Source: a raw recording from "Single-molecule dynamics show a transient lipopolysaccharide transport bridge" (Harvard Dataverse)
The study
The authors follow single dye-labelled subunits (LptA, B, C, D or E) of the machine that carries lipopolysaccharide from the inner to the outer membrane of bacteria (live Escherichia coli, inferred), by TIRF microscopy, which lights only the cell side next to the coverslip.

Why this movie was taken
It is one of many recordings collected to track LptB, the cytoplasmic ATPase of the inner-membrane complex, with and without extra wild-type LptC. These cells carry arabinose-inducible LptC but got no arabinose (control). Yellow to white: labelled LptB (tag and dye unknown). Blue: cell bodies from one inverted phase-contrast still taken about 24 s earlier, repeated in every frame, so it cannot show change and may be offset. 150 frames, 0.10 s apart, 0 to 15.2 s of a 51 s recording; no stimulus. Crop 30.7 µm wide, 0.080 µm per pixel after 2x enlargement; lightly smoothed, static background subtracted, fixed contrast, brightest objects saturated, no bleach or drift correction. Spots can vanish by bleaching, blinking or leaving the lit zone; some may be dye on the glass. Brightness and spot counts are not comparable between movies.

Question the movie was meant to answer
How do LptB spots move or stay in place in cells without induced extra LptC, for comparison with induced cells?

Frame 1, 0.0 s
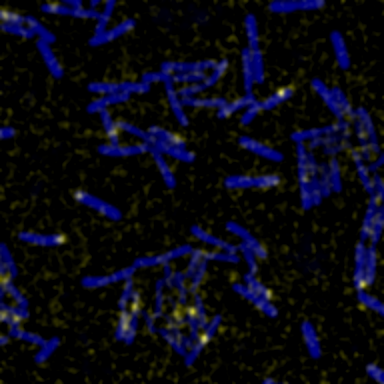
These E. coli cells export lipopolysaccharide (LPS) with the Lpt machine. From other work, a dimer of LptB, the cytoplasmic ATPase, couples to LptF and LptG in the inner membrane. ATP hydrolysis by LptB lets this complex extract LPS from the bilayer and push it through LptC and a periplasmic LptA bridge to LptD and LptE in the outer membrane, renewing the permeability barrier as the cell grows. LptB itself never crosses the membrane, so its motion reports on its partners. A complex bridged to the slow-moving outer membrane should stay nearly still, an unbridged one should wander in the inner membrane, and LptB free in the cytoplasm should move too fast to form a sharp spot within 0.1 s. The experiment asks how LptB divides among such states without induced extra LptC.

At the start, only some rods carry compact LptB spots, several near a pole or along an edge, while others show weak, patchy signal or almost none. The compact spots probably mark LptB held at the membrane for much of the exposure. Those in the crowded lower cluster cannot all be assigned to a cell, and some may be dye on the glass or displaced from the earlier cell image. One frame cannot separate bridged from mobile LptB; persistence in place over the next seconds will be the test.

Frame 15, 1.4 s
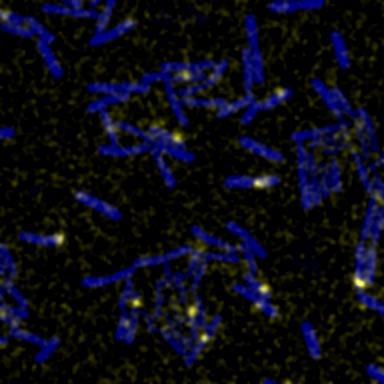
Two behaviours of LptB now begin to separate. In several cells LptB holds its place for 1.4 s: spots at the pole of the lone cell on the left, near the tip of another rod, and at two sites in the crowded lower cluster flicker in brightness but shift little. An inner-membrane complex diffusing at a typical rate (roughly 0.05 µm²/s, assumed) would probably stray about half a micrometre, so these molecules look restrained, as a bridge to the outer membrane would predict. Confinement at a pole, aggregation or dye on glass could look the same.

Elsewhere LptB signal is brief. One isolated rod shows a bright spot at 0.5 s, only weak signal by 0.9 s, then a spot nearer mid-cell. In a touching pair, signal shifts over 1 µm within 0.2 s, too fast for typical membrane diffusion; probably different molecules appeared and vanished, or LptB moved through cytoplasm.

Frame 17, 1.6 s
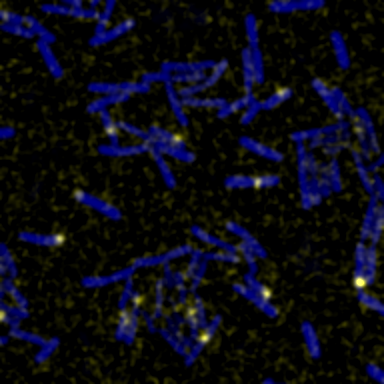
LptB keeps showing both restrained and mobile behaviour, though 0.2 s adds only a short stretch to each track. LptB at the pole of the lone left cell, at the lowest site in the crowded cluster and at the very bright site by the long right-hand rods stays put, so restraint still fits. The very bright site is saturated and could be several LptB molecules, an aggregate or dye.

In the touching pair, one LptB spot drifts about 0.4 to 0.5 µm, moving the same way in both steps and staying compact. That suggests LptB in an unbridged inner-membrane complex, although two steps cannot exclude a switch between nearby molecules. The second spot in this pair is gone by 1.6 s.

In the isolated rod, LptB signal shrinks from an elongated patch to a dimmer, compact spot by 1.5 s, probably because one of two nearby molecules bleached, blinked or moved away. In two adjoining rods at the cluster's left, LptB signal becomes more smeared, perhaps from movement during each exposure.

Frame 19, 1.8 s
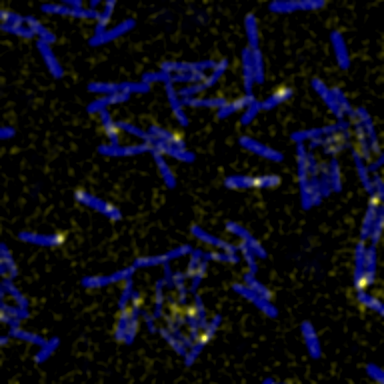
LptB in some cells enters or leaves view within 0.1 to 0.2 s, while other LptB stays restrained. In the rod just above the lone left cell, LptB persists at one pole, and a second spot forms near the opposite end at 1.7 s and stays there at 1.8 s. Where the long right-hand rods meet, a compact spot appears abruptly at 1.8 s. These could be LptB docking from the cytoplasm, complexes diffusing in from the unlit side of the cell, or dyes recovering from a dark state.

In the touching pair, the drifting LptB fades by 1.7 s and is nearly gone by 1.8 s, so its track is too short to confirm an unbridged complex. The smeared signal in the cluster's left rods also weakens.

LptB at the lone left cell's pole, the isolated rod's mid-cell and the cluster's lowest site hardly moves, still consistent with bridging. The very bright site dims and partly recovers, so its signal is not constant, but this does not reveal how many molecules it holds.

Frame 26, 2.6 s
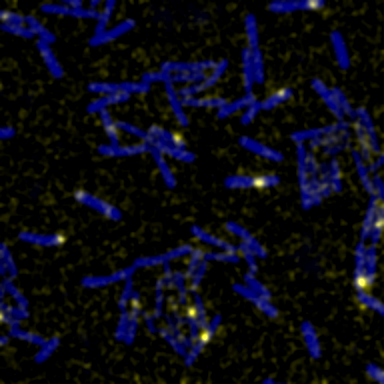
LptB at the very bright site by the long right-hand rods now looks like a small, changing group rather than one fixed complex. Its compact signal spreads along the rod at 2.2 s, shows two peaks roughly half a micrometre apart at 2.3 s, and is compact again by 2.6 s. More than one LptB is probably involved, with at least one moving or switching on and off, so a single bridged complex, or dye on glass alone, no longer fits my earlier reading of this site as simply staying put.

Farther up those rods, another LptB spot appears at 2.0 s and stays until 2.6 s. It is about 2 µm from the spot seen at 1.8 s, which remains faintly visible, so it is probably a different molecule. LptB also appears near a pole of the uppermost right-hand rod by 2.4 s, whereas signal in the forked rods beside the lower cluster lasts only briefly.

LptB at the lone left cell's pole, the isolated rod's mid-cell and two lower-cluster sites still barely moves, strengthening restraint but not proving bridging.

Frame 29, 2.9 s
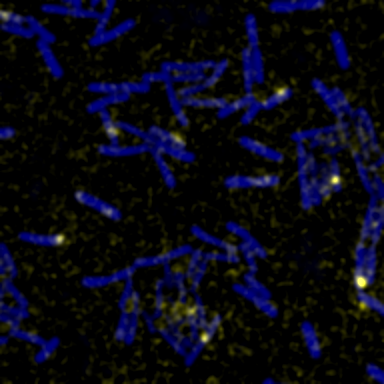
LptB in the isolated rod dims without leaving its mid-cell position. The bright spot of 2.6 s falls to about a third of its signal by 2.8 s, but a weak peak stays at the same place to 2.9 s, when a second weak signal shows about 0.7 µm nearer the pole. A dye flicker, or one of two molecules going dark, fits better than release of a restrained complex; mobile LptB in the same half of the cell could add the spread signal. Farther up the long right-hand rods, LptB seen since 2.0 s holds position through 2.8 s and is gone at 2.9 s. An abrupt loss without prior drift fits bleaching, blinking or quick departure.

In the box-shaped cluster, LptB appears along an edge at 2.7 s as an elongated spot, then tightens and shifts about 0.4 µm between 2.8 and 2.9 s. It is probably unbridged, though this step is large for my assumed membrane diffusion and could be a molecule switch.

LptB at the lone left cell's pole and the lower cluster's lowest site still holds.

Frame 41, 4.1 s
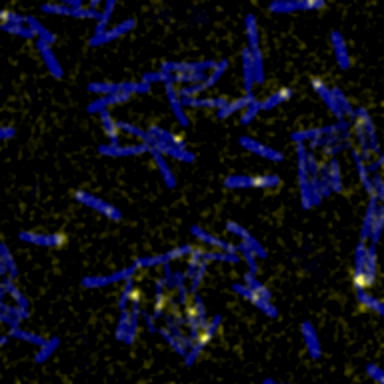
LptB keeps switching between brief, moving and held states. In the cluster's left rods, an LptB spot emerges by 3.5 s and creeps about half a micrometre, mostly one way along a rod, by 4.1 s. This distance suits an unbridged inner-membrane complex, though a switch between molecules remains possible. A neighbouring spot that appears at about the same time stays nearly in place, so a bridged complex is one explanation. In the touching pair, LptB shows two peaks about 1 µm apart at 3.5 s, one at 3.7 s and almost none at 3.9 s, before a weaker spot appears between those positions by 4.1 s. The box-shaped cluster's spot shifts again, then is lost by 3.3 s.

The isolated rod's LptB is compact at its mid-cell position again from 3.0 s and keeps within about 0.2 µm of it to 4.1 s, as expected for one restrained complex whose dye flickers.

The lower cluster's lowest LptB has now held for 4.1 s with less than 0.1 µm of scatter, so free membrane diffusion is increasingly unlikely. A bridge or stuck dye could do this, and dye on or near the glass is real: a very bright spot flashes for one frame at 3.2 s, over 1 µm from any imaged rod.

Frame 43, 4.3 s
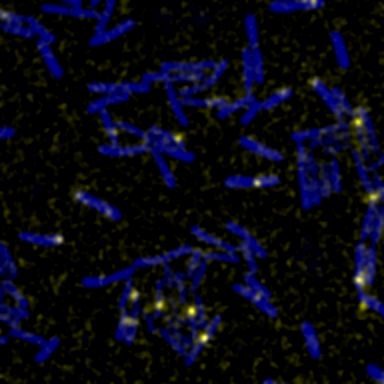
LptB comes into view at new sites while most held LptB stays put, as expected if labelled molecules keep joining the membrane-held population or entering the lit zone. Where the long right-hand rods meet, LptB appears at 4.2 s and remains at 4.3 s, close to where one appeared at 1.8 s. This could be a new docking, diffusion into view or the same dye recovering. Near the top of those rods, faint LptB sharpens into a bright spot, perhaps because it slowed.

In the cluster's left rods, a second LptB appears at 4.2 s about 2 µm from the first, which is still there but dimmer, so it is probably a different molecule. By 4.3 s its signal widens across adjoining rods, suggesting movement during the exposure or a second molecule.

The very bright site spreads and then contracts dimmer, again fitting several LptB. LptB at the lone left cell's pole and three lower-cluster sites holds, but 0.2 s adds little evidence for bridging.

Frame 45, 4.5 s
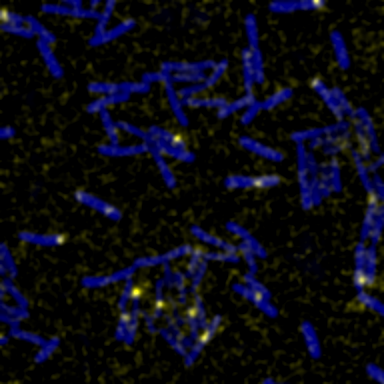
Several LptB molecules leave the held or visible state within one or two frames. Near the top of the long right-hand rods, the spot that sharpened at 4.3 s is gone at 4.4 s, with only diffuse signal nearby by 4.5 s. My suggestion that LptB slowed there now looks weak, because a stop of about one frame could equally be a blink or a brief pass through the lit zone. Where those rods meet, LptB fades over 0.2 s without clear movement, which fits dye loss or departure.

In the isolated rod, LptB spreads along half the cell at 4.4 s and is partly compact again at 4.5 s, much as around 2.8 s. A mobile LptB sharing this cell with a restrained, flickering one could explain both episodes.

In the cluster's left rods, the upper LptB shifts about 0.3 µm and brightens, while the lower signal narrows onto one rod. The cluster's lowest LptB dims and stretches slightly but keeps its place, so restraint still fits.

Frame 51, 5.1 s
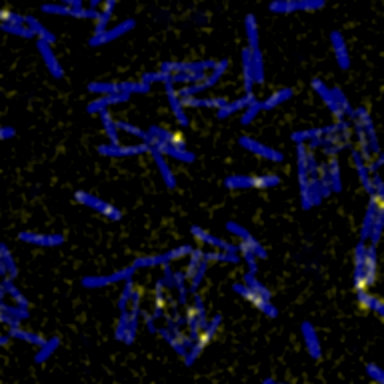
LptB at the pole of the lone left cell ends its long stay. It holds position through 4.7 s, dims in place at 4.8 s and is absent from 4.9 to 5.1 s. Loss without drift fits dye loss or release faster than these exposures can follow, so this molecule's time in view is only a lower limit on how long a complex might stay bridged.

Where the long right-hand rods meet, the LptB I thought was fading in fact persists, close to one position until 4.8 s. It brightens at 4.9 s, two peaks about 0.7 µm apart are lit together at 5.0 s, and only the farther one remains at 5.1 s. This is more simply a handover between two LptB molecules, perhaps in adjoining rods, than one complex creeping. Farther up, LptB is lit from 4.6 to 4.8 s at the place that was bright at 4.3 s, so it may be the same molecule after a blink.

In the cluster's left rods, the upper LptB dims, stretches at 4.7 s and is nearly gone by 5.0 s. The lowest cluster site and the isolated rod's mid-cell LptB flicker but hold, so restraint still fits.

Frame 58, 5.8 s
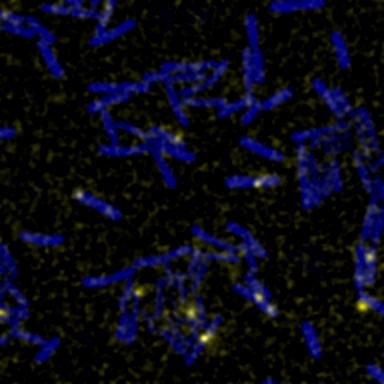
LptB leaves one membrane site abruptly while other sites keep or regain it. At the tips of the long right-hand rods, the very bright LptB holds position through 5.6 s, is faint at 5.7 s and gone at 5.8 s. Loss without drift fits dye bleaching or blinking, or a fast release. A second spot about 1.7 µm away brightens by 5.8 s, but it has flickered in one place since early in the movie, so the first need not have jumped there. This second spot sits about 0.3 µm outside the nearest imaged rod, so it may be dye on the glass rather than LptB in a cell. LptB at the edge of the star-shaped group of rods dims at 5.8 s but stays in place.

In the touching pair beside the lower cluster, LptB appears near a pole at 5.3 s and stays there to 5.8 s, while LptB about 1.5 µm away also persists. These look like two restrained molecules, though polar crowding could hold one.

The isolated rod's LptB spreads, then is compact at the same mid-cell site by 5.8 s, favouring a lasting, flickering site over repeated new arrivals. The lower cluster's lowest LptB has now held for 5.8 s, consistent with bridging or stuck dye.

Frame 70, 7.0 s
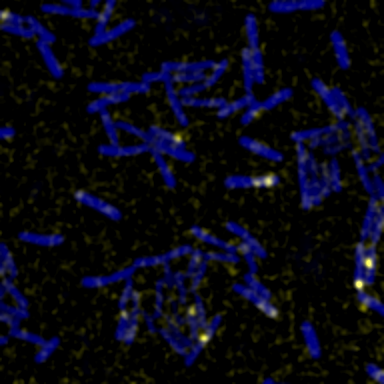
LptB lights up again at the tip of the long right-hand rods, where the very bright site had been dark since 5.8 s. From 6.7 s a spot lies within about 0.4 µm of the old position and is intense by 7.0 s, so that departure may have been a long blink, although a new molecule reaching the same tip would look alike. The lone left cell's pole, in contrast, stays empty, favouring bleaching or release there. At one pole of the rod just above it, LptB has held since the start, and LptB at the star-shaped group's edge flickers without leaving.

Among the long right-hand rods, one LptB creeps about 0.6 to 0.7 µm along its cell by 6.4 s, then stays within about 0.25 µm to 7.0 s. This fits a wandering complex becoming bridged or confined, but 0.6 s of rest could be chance.

In the isolated rod, LptB dims and spreads, then a second peak joins the mid-cell one about 0.9 µm away from 6.8 s and is the brighter by 7.0 s, so at least two molecules are present. The touching pair loses its inner LptB by 6.6 s, while its polar signal flickers. The lower cluster's lowest LptB dims and recovers, and has held for 7.0 s.

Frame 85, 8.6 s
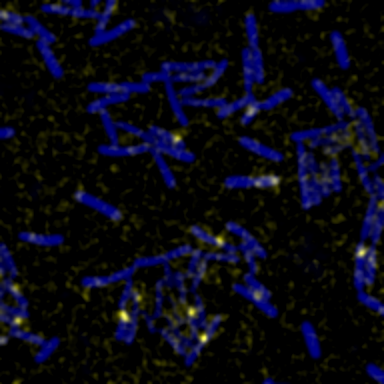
LptB turns over at some membrane sites while holding at others. Among the long right-hand rods, the LptB that had come to rest by 7.0 s is joined at 7.2 s by a second about 0.7 to 0.9 µm away. The first keeps near its place until about 7.7 s, nearly 1.5 s of rest in all, so confinement or bridging after wandering remains possible. Both fade out by 8.1 s. The tip LptB dims in place before it too is lost. Another LptB, seen in the left rod around 7.2 s and bright by 8.4 s, may be a new molecule or one relit.

The isolated rod shows both behaviours side by side. One LptB stays at mid-cell throughout, while the brighter second one holds until 7.8 s and then shifts about half a micrometre toward the pole by 8.2 s, as an unbridged or newly released complex might. The touching pair loses its polar LptB by 7.5 s, while LptB is faintly visible again from 7.7 s and back at the inner site by 8.2 s.

Two lower-cluster sites barely move throughout, the lowest now for 8.6 s, and LptB at the star-shaped group's edge also persists. These remain the best candidates for bridged complexes, though stuck dye would also persist.

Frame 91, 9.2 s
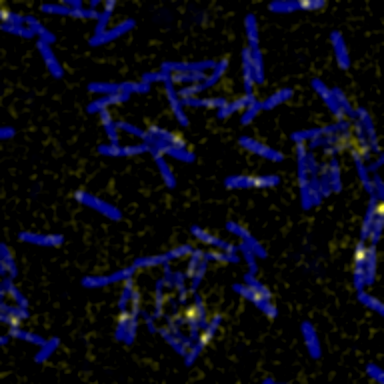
LptB in the isolated rod resolves into one lasting and one passing molecule. The second LptB, which had moved poleward, is gone by 8.7 s, while the mid-cell LptB about 1.4 µm away stays within roughly 0.2 µm to 9.2 s, alone again at the site it has kept. Two LptB molecules in one cell thus behaved differently, one restrained and one mobile.

In the rod above the lower cluster, LptB slides about half a micrometre along the cell between 8.6 and 8.9 s, dimming as it goes, and is then lost. An unbridged inner-membrane complex that bleached or moved out of the lit zone would look like this.

Along the long right-hand rods, LptB in the left rod almost fades around 9.0 s, then brightens at nearly the same place, probably a blink rather than release and rebinding. About 4 µm away, weak LptB signal becomes intense from 9.0 s, through arrival, relighting or a second molecule.

LptB in the touching pair and at the three brightest lower-cluster sites flickers but holds. The lowest reaches 9.2 s, compatible with a bridge or stuck dye.

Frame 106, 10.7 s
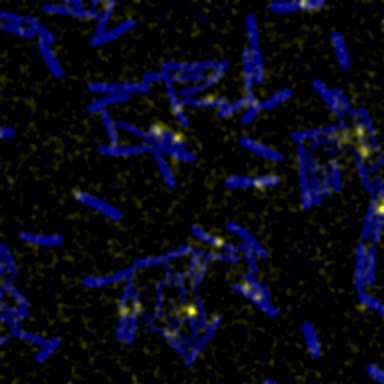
Restraint of LptB at the lower cluster's lowest site, my longest-running bridge candidate, ends here: it is in place at 9.2 s, gone by 9.4 s and not back by 10.7 s. Loss without visible drift fits bleaching, a long dark state or rapid release, and cannot rule out dye on glass. LptB at the brightest site in that cluster still holds within about 0.2 µm.

In the touching pair, inner LptB stays put while polar LptB, visible again at 9.4 s, appears stepwise closer to it, moving about 1 µm between 9.7 and 10.4 s. This may be an unbridged complex passing a restrained one, though such steps are large for my assumed diffusion rate and a third LptB signal appears by 10.2 s, so molecule switches are possible.

LptB in the left long rod is lost by 10.0 s, while the intense LptB about 4 µm away holds. LptB at the star-shaped group's edge persists, joined by another about 1.7 µm away. The isolated rod's mid-cell signal spreads, then tightens at the same site.

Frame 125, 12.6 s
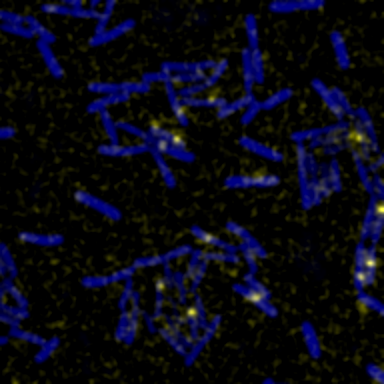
LptB gains new held molecules while some old sites empty, so the membrane-held population keeps exchanging or relighting. At the tip of the long right-hand rods, LptB is lit again from 11.1 s at the position of the earlier very bright site, creeps about half a micrometre or less, and is still there at 12.6 s. A second appears about 1.4 µm away by 12.3 s while the first remains, so they are different molecules. In the lower cluster, LptB comes into view by 11.5 s and from 11.9 s keeps within about 0.2 µm. Each could be docking, diffusing into view or leaving a dark state.

In the rod above the lower cluster, LptB shifts about 1 µm along the cell over 1.9 s, dimming midway. This pace suits an unbridged inner-membrane complex, though a molecule switch during the dim phase is possible.

The isolated rod's mid-cell LptB loses its compact form by 11.3 s and does not clearly regain it, a longer gap than in earlier flickers, which favours bleaching or release.

Inner LptB in the touching pair, LptB at the star-shaped group's edge and at the lower cluster's brightest site hold, still consistent with bridging.

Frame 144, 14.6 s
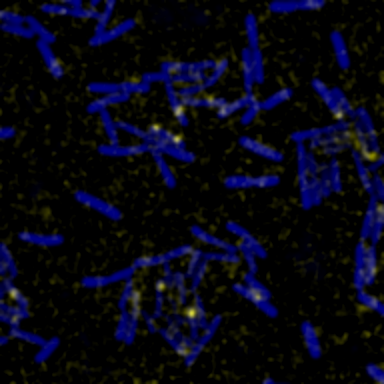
LptB is lost from several long-held sites in this interval, while one molecule shows slow membrane travel. Along the long right-hand rods, the intense LptB that had held since 9.0 s dims at 13.3 s and is gone at 13.4 s, without drift, through bleaching, blinking or release. At one pole of the rod just above the lone left cell, LptB present since the start is last seen near 13.4 s. Near the long rods' tip, LptB moves back and forth but makes a net shift of about 0.7 µm tipward between 12.6 and 14.3 s and is gone by 14.5 s, as an unbridged complex drifting to the pole might. Its neighbour fades almost in place.

In the touching pair, LptB splits into two peaks about 0.9 µm apart at 13.7 s, then only the inner one remains. So the inner signal I treated as one held molecule probably includes at least two.

The isolated rod shows LptB at one pole only around 13.1 to 13.7 s; the old mid-cell position stays without a compact spot, strengthening loss there by bleaching or release.

LptB at the star-shaped group's edge and two lower-cluster sites still holds, best explained by bridging or stuck dye.

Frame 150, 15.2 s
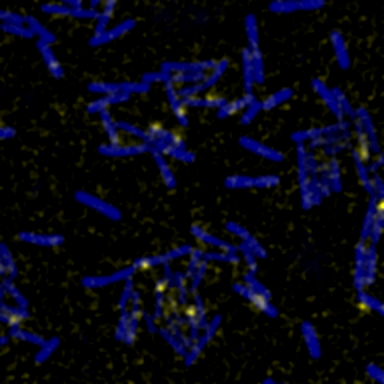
LptB shows held, moving and fleeting behaviour to the end. In the end-to-end rods that border the lower cluster at its upper left, LptB becomes compact by 14.7 s, stays nearly in place to 15.0 s, then shifts about 0.4 µm in the last 0.2 s, partly across the rod. One unbridged complex or a switch between nearby molecules could do this. In the touching pair, LptB signal shifts about 0.4 µm poleward but stretches and splits, again suggesting at least two molecules.

Beside the box-shaped cluster, LptB in a long right-hand rod holds until 15.0 s, then dims and spreads along the cell, through release or a change in which molecules are lit.

The two lower-cluster sites and both star-shaped group sites flicker in place, fitting bridges. However, a compact spot flashes at 15.0 s about 1.3 µm from the nearest imaged rod, and a dim spot about 0.9 µm from the rods has blinked at one fixed place through the movie, so dye near the glass is a real caveat even for sites that stay put.

Without induced LptC, LptB thus appears mixed between restrained and mobile, but blinking and unclear identities prevent estimating the fractions here.

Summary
In E. coli, LptB hydrolyses ATP to drive LptFG, which sends lipopolysaccharide through LptC and a periplasmic LptA bridge to the outer membrane. LptB stays cytoplasmic, so its motion should report whether its complex is bridged (nearly still) or wandering in the inner membrane.

Some LptB stayed in place for seconds. The lower cluster's brightest site and the star-shaped group's edge kept LptB in every frame through 15.2 s, scattering by only about 0.04 µm. The cluster's lowest site held from 0.0 to 9.2 s, the pole of the rod above the lone left cell to about 13.4 s, and the lone left cell's pole to 4.8 s. Other LptB moved: about 0.5 µm by 4.1 s in the cluster's left rods, about 0.5 µm from 7.8 to 8.2 s in the isolated rod, and, in the rod above the cluster, about 0.5 µm from 8.6 to 8.9 s and about 1 µm from 10.7 to 12.6 s. Many signals lasted only 0.1 to 0.5 s. Many losses came without drift. The tip of the long right-hand rods relit from 6.7 s while the lone left cell's pole never did, so disappearance alone cannot be read as release.

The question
The movie answers this partly. Without induced LptC, some LptB appears restrained and some mobile. The two lower-cluster sites, the star-shaped group's edge and the isolated rod's mid-cell site best show restraint, as bridging predicts. Other explanations remain. In other work an outer-membrane receptor stayed within about 0.2 µm, but the inner-membrane protein TonB was also confined, to less than 0.3 µm (PMC5147803), so restraint need not mean a bridge. Fixed, blinking spots outside the cells here show that stuck dye can look alike. The moving episodes best show mobility at a pace that could suit unbridged inner-membrane complexes, though switches between molecules could contribute. Blinking, overlapping molecules and crowded cells prevent me from giving fractions or bridge lifetimes. An effect of extra LptC cannot be judged from this recording alone.

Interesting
First, the isolated rod held LptB at one site near mid-cell from about 1.1 to 11.2 s, flickering but scattering by only about 0.05 µm, while a second LptB in the same cell appeared at 6.8 s, moved poleward and was gone by 8.7 s. This could be a bridged and an unbridged complex side by side. Confidence in the two behaviours is high, in their cause low. Two-colour labelling of LptB with LptD would test it.

Second, LptB was lit at the tip of the long right-hand rods in separate periods (0.0 to 5.7, 6.7 to 8.0 and 11.1 to 14.4 s), wandering over 0.7 to 0.9 µm and sometimes showing two peaks. Several LptB may gather at this pole, or a few dyes may blink. Confidence in recurrence is high, in recruitment low; many longer tracks with a non-blinking dye would help.

Third, at least two isolated rods show no compact LptB in any frame, while others show it repeatedly. Sparse labelling or uneven contact with the lit zone is likely, but LptB amount or assembly may differ between cells. Confidence in a biological difference is low; total LptB could be measured per cell alongside a uniform membrane marker.

